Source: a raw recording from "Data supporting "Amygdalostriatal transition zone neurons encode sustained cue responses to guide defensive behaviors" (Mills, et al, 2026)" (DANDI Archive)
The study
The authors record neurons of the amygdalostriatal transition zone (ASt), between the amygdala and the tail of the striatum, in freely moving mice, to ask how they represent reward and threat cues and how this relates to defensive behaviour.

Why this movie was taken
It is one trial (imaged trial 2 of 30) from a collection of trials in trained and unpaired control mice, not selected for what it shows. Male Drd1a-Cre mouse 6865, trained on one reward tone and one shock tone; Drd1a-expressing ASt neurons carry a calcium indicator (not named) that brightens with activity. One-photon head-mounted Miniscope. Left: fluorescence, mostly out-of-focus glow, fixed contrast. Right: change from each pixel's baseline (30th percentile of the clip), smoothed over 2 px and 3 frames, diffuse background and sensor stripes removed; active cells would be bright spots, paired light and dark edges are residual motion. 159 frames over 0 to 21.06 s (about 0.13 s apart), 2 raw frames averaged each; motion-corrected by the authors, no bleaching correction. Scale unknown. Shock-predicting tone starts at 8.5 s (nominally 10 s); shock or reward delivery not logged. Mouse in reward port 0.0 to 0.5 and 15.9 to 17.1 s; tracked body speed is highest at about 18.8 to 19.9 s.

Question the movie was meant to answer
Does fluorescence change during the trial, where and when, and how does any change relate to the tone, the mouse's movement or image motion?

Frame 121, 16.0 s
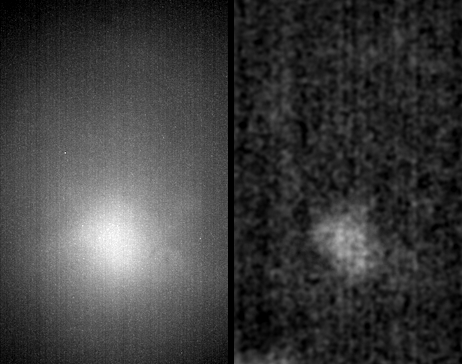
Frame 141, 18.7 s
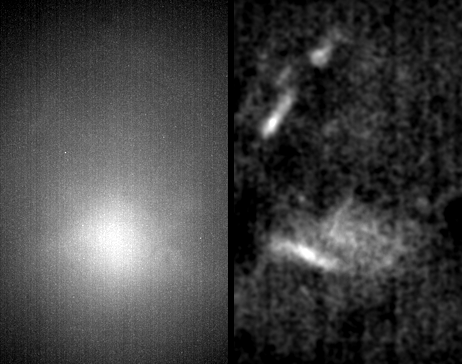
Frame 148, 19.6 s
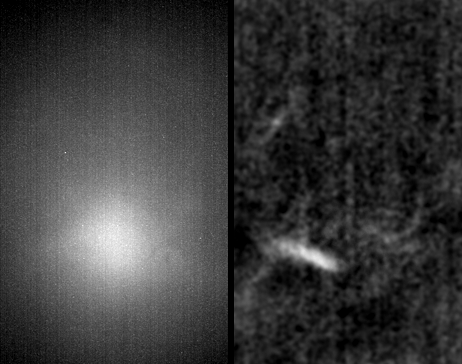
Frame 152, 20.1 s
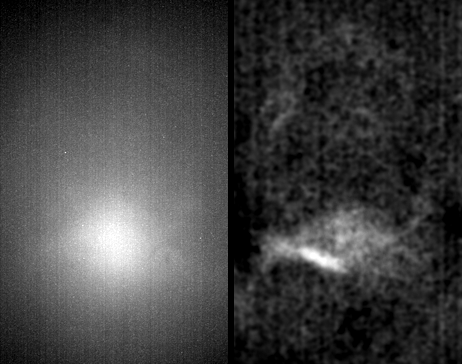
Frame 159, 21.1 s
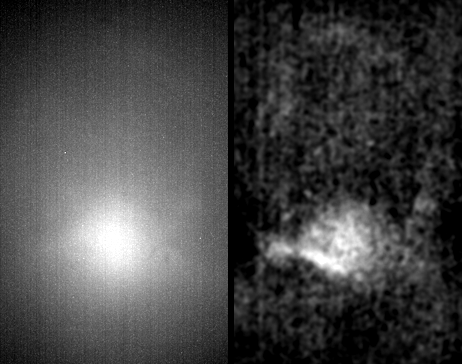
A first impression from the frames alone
The late local signals look like parts of a branching network, which suggests vessels. Seen: from 18.7 s a faint limb runs from the outer end of the near streak, a thin line crosses the elevation at 18.7 to 19.7 s, and another faint line lies on the opposite flank from about 19.2 to 21.1 s. The distant streak and spot also lie on one line, with a weaker segment between them. Known: blood absorbs excitation and emitted light, so vessel displacement, compression or a calibre change alters fluorescence. Inference: vessels becoming less absorbing or displaced after the startle could give long, branched, partly discontinuous bright signals without spiking. Calibre change alone would probably be too slow for the one-frame onset, so compression or a focus change would be needed.

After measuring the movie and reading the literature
Shock-time streaks: probably nerve-cell parts, not vessel network
Around the time the shock was due, in one trial of one mouse, two bright streaks and a spot appeared deep in the brain, but they brightened at two different times and the faint lines said to join them barely exceed noise, so a single network of blood vessels is not supported, while nerve-cell activity is likelier but not proven.

What cannot be tested comes first: no repeat trials of this mouse, no calcium-independent channel, no angiogram and no focal-position record are available. Cause and tissue identity are therefore inferred, from 1 trial of 1 mouse.

Seen: of seven elements in the proposed network, three are clear. Near streak, far streak and spot reach 1.09, 2.21 and 2.65% against earlier maxima of 0.49, 0.76 and 0.38% at the same places, and they also exceed every earlier single frame. A fourth, the limb, stands out only after averaging frames. The crossing line and opposite-flank line barely pass their own noise; the segment between far streak and spot does not.

The three clear signals do not behave as one structure. Far streak and spot reach half-height at 18.45 and 18.44 s; the near streak follows 0.28 s later (95% 0.19-0.40 s) and decays about twice as slowly. With the connecting lines weak, a single vessel network is not supported. Separate vessels are harder to judge. Had the brightening been the full unmasking of a dark vessel, near and far streaks should have been darker beforehand than they were (0 of 60 injected lines each matched the observed values), but the spot was dark enough to fit (62%). Compression was not tested.

Evidence against a neural reading is also substantial. The image geometry changes at the same frame and stays changed, beyond what the authors' rigid correction can undo. Motion edges mark the near-streak place at 5.1-5.3 s, and similar faint lines recur in frames 1-5 and 130. Yet the bright signals fade while the displacement stays, and a lateral shift does not reproduce them (r 0.08-0.22, like quiet frames; synthetic shifts at least 0.81). Focus change remains open.

Could processing have made them? Not the display: they are in the raw panel. Baseline division adds shallow dark margins, and averaging makes the limb visible; neither makes the three clear signals.

Elongated or branched transients occur in 2 of 5 other movies, neither at a shock-tone end; in K035 a tree lights with a round body, as a neuron would. I put neural structures at about 60%, motion or focus at 30%, vessels at 8%.

The source paper already reports shock responses in subsets of Drd1a+ ASt neurons, and PMC9897731 in a neighbouring region. Only the streak shape and two-step timing are left as new. This is an ordinary result with motion-contaminated faint lines.

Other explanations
1. RESIDUAL MOTION, DEFORMATION OR FOCUS CHANGE: about 30% for the 3 clear signals; about 65% for limb, crossing line and flank line. For: block-wise displacement steps from about 0.1-0.3 px (frames 121-130) to 0.2-2.5 px with different directions across the field, still present in frames 150-157; authors' correction is rigid; paired edges at 5.1-5.3 s; recurrence of the lines around port visits; the limb stays up like the displacement. Against: the 3 clear signals decay while the displacement stays; a lateral shift fails the template test. A focus change was tested only by blur/sharpen proxies (best r 0.30 near) and is not excluded.
2. VESSELS becoming less absorbing or displaced: about 8% for any clear signal; about 3% as one connected network. For: elongated shape; vessel-like brightening at locomotion onset is documented (PMC12119086); the spot lies on a dark place. Against: connecting parts are marginal or absent (3 of 3), timing differs, and near and far lines were not dark before. Injection control: a dark line as deep as the later brightening gave a static value as high as observed in 0 of 60 trials for near, 0 of 60 for far, 3% for limb, but 62% for the spot. So full unmasking is disfavoured for near and far, and the spot is compatible with a vessel. The map is weak in general: it flags an injected line at the 5% level in only 13-38% of cases. Compression or displacement of a vessel was not tested.
3. ILLUMINATION, SATURATION, DISPLAY: about 2%. No duplicated frames; the signals are in the raw panel and absent in the dimmest frames: far at most 0.6%, near 0.3%, spot 0.4%.

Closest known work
Nearest: PMC13592531 (source, opened in passages): same mouse line, region, indicator and task; shock responses in subsets of Drd1a+ neurons; differs in per-cell data, no streak-like signals found. What is left as new: only the shape (streaks) and the two-step timing, in 1 trial of 1 mouse.
PMC9897731 (opened in passages): 45 of 163 D1R+ ventral tail-striatum neurons respond to footshock under a miniscope; neighbouring region; differs in cell ROIs.
PMC12119086 (opened in passages): hemodynamic occlusion, sometimes vessel-shaped brightening at locomotion onset; supports the vessel rival in principle; differs in cortex, GFP, mostly two-photon.
PMC6338468 (opened in passages): one-photon striatal neuropil signal attributed to axodendritic arbors; supports processes being visible, in cholinergic cells and as diffuse signal.
PMC5871355 (opened in passages): CNMF-E; lists vessel hemodynamics and focal drift as background and mentions axon or dendrite segments; a method.
PMC7318612 (not opened; search abstract only): z-motion correction using a blood-vessel marker.

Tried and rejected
- Static vessel map: dominated by sensor noise. Injection control shows low power, so percentiles alone are no longer used as evidence.
- Global registration failed on a software argument; gradient regression over the lower field and over its right half gave opposite x signs, so no single rigid shift is quoted.
- NMF: far streak and spot share one brief component; near streak spread over several, not interpreted.
- Random-line z below about 6 not trusted: an unremarkable line reached 5.7 in a quiet period.
- ROI traces rose at the 0.8 s dimming, but ridge contrast there did not (far 0.6% at most), so ROI means were replaced by ridge contrast.
- Earlier statement that the port visit drives the near streak: dropped to a coincidence in time.

